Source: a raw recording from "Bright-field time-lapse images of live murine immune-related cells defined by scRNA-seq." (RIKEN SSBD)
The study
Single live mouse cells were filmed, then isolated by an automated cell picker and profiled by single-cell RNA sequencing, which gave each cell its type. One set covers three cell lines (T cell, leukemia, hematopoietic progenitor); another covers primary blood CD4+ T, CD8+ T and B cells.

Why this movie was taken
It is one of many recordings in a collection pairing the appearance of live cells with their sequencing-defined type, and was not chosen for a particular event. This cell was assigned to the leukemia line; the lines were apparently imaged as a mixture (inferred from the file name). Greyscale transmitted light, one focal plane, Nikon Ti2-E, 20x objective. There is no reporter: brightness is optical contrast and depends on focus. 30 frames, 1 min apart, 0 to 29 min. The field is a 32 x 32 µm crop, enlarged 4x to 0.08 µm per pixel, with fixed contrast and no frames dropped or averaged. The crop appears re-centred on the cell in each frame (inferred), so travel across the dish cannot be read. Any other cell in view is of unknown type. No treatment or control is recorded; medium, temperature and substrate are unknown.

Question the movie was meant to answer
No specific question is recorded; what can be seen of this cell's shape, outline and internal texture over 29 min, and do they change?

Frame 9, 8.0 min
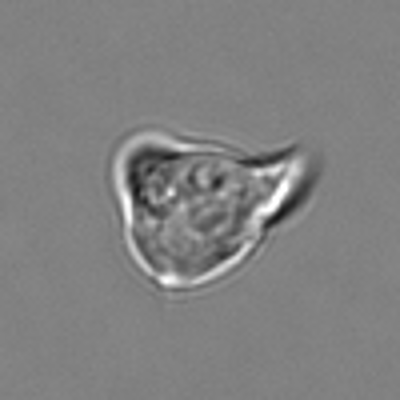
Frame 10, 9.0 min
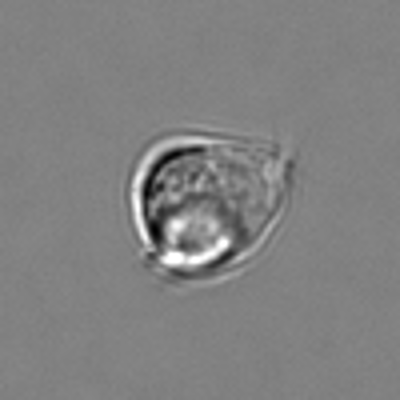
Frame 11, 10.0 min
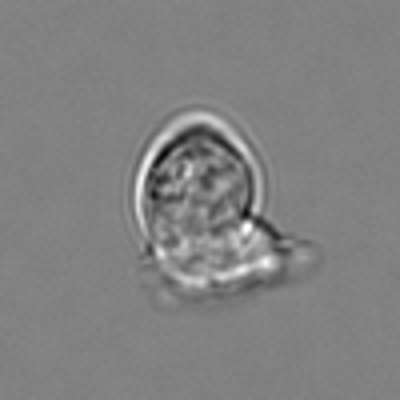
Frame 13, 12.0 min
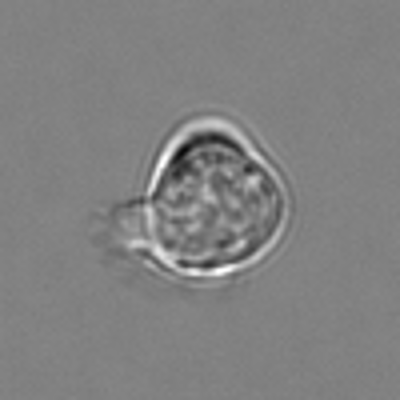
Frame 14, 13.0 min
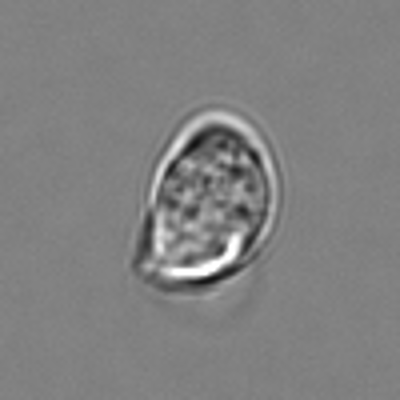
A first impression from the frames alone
Some 'retractions' may be a loosely attached cell tipping its protrusion along the optical axis. Seen: several compact forms (9, 21, 26 min, and the round body at 29 min) appear together with intense bright patches with dark borders inside or beside the outline. Between 20 and 21 min the cell goes from an oval about 14 µm long to a disc about 10–11 µm across while a blurred folded pocket appears at one corner. Inference: if the protrusion swings up or down instead of being reabsorbed, it would be seen end-on as a bright out-of-focus patch over a rounder footprint. That would make the one-minute protrusion lifetimes partly a matter of orientation. The notes read these frames mainly as contraction and thickening. Ovals at 20 and 28 min with little or only local bright structure suggest that real retraction also happens.

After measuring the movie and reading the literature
Leukemia cell's shrinking outline hides out-of-plane material
In this one leukemia cell, 5 of 7 sudden losses of outlined area came with a bright patch of the kind expected from material raised out of focus, so some apparent retractions may be partly a viewing effect, but one focal plane cannot show whether a protrusion tipped or a new fold rose.

A mouse leukemia cell filmed for half an hour keeps throwing out sheets, tails and stalks that have changed a minute later. Are some disappearances a protrusion tipped along the line of sight? One focal plane at one-minute steps cannot settle that, and the measurement that might have favoured tipping did not: bright patches do not replace visible protrusions (r -0.07).

What is seen is narrower. In this cell, 5 of 7 sudden losses of outlined area come with a growing bright patch, one with a shrinking patch and one with neither; when area recovers, the patch shrinks in 6 of 7. The link holds after removing slow drift in both quantities (-0.64), over many thresholds and in both halves. It follows area, not elongation. Some frames contradict the first reader: a form with a long tail at 17 min has a strong patch, and the 28-min oval is not patch-free.

In simulated bright-field images, a cell that withdraws its tail into a smooth sphere shows no patch, while material tilted or raised toward the lamp shows a bright one. So smooth rounding alone is a poor account of the patch frames. But outlined by the same method, a large upper fold gives the same patch as a tail tilted by 60 degrees, and no simulated shape reached the real patch of 8 um2 with a 15% area loss. Patches lie on the side of the protrusion in the same minute, but not a minute or two before or after, which a new fold also predicts.

Repetition is weak. In two other polarised leukemia cells only 7 of 21 area drops come with a growing patch, and in one the correlation changes sign with threshold. One does show its front becoming bright, dark-edged and blurred, then sharp again. A round leukemia cell shows no patches. A nearly round T cell has an anticorrelation too (-0.42), so the correlation alone is not a signature of tipping.

The flat projection could itself have produced the apparent retractions; that is the point of the finding. The crop is re-centred, so attachment and travel cannot be read, and no frames were averaged or dropped. Clipping is slight; slow focus drift is possible.

The record is silent. The nearest paper opened describes tail-attached Dictyostelium whose free bodies wave; leukemic HL-60 sheets are known to be hard to see in two dimensions. What is left as new is a measured caution from one cell. Out-of-plane material is likely (about 70%); tipping as a unit is possible (15-20%) and untested.

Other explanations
1. Retraction followed by a new upward fold or ruffle, or mixed thickening: about 50%. For: big-fold simulation equals the tilt patch; patches coexist with visible protrusions; bright bands lie along visible flanges at 8, 10, 16, 17 min; co-location only in the same minute. Against: folds lower the simulated outline by only 1-4% except at small size; the real drop was 15% at 21 min.
2. In-plane retraction with unrelated patch: about 15%. For: 2 of 7 drops in this cell and 14 of 21 in the two sister cells lack a patch rise; the 20-min oval has almost no patch. Against: detrended correlation, main movie.
3. Focus drift of the whole cell: about 10%. For: granule contrast trend, weak halo-area link. Against: patches are local, and the correlation survives detrending.
4. Outline missing blurred protrusions, so lowering area: not separable from out-of-plane material; result stable over thresholds.
5. Vacuole or swallowed body for the ring at 9 min: not testable.

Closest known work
Nearest, PMC3212573 (opened): Dictyostelium attached only by the tail with the rest free in suspension, sometimes waving; 5-10% of wild type, 83% of talinB-null cells; inverted 20x microscope, 1 frame/s, attachment judged partly by focal plane. Same: a freely moving front inferred from focus. Differs: species; waving described left-right; no bright-patch or footprint measure. Left as new: only a measured footprint-patch link in one mouse leukemia cell.
PMC3305346 (opened passages): Dictyostelium adhering only at the back swing over a cliff edge. Differs: engineered surface, no claim about apparent retraction.
PMC5614560 (opened passages): HL-60 pseudopods are free-standing sheets and rosettes, often far from the coverslip and not easily identified in 2D projections. Differs: human line, volumetric; favours the fold rival.
PMC5974884 (opened, abstract only): pseudopod extension has an important 3D component.
PMC11520405 (not opened, abstract): out-of-focus immune cells are unavoidable in label-free films.

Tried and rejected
- Rim polarity as a height sign: rejected; it calls up to 46% of the rim of the round control reversed.
- Apparent volume (partial -0.54 with patch): a flat oval rounding up would do the same, and the halo is included.
- Patch azimuth against protrusion azimuth 1-2 min earlier or later: none of four lags significant (p 0.44-0.80). Against a persistent protrusion that tips and returns, though weak since protrusions turn fast.
- First simulation had its folds on the objective side; replaced by checks.
- First patch metric counted the halo; replaced in a check.
- A check was a syntax error, rerun as a check.
- Corrected on review: plate12_9 times (6, 8, 9 min) had been given as frame numbers; event counts added, and the claim of a clear repeat withdrawn.

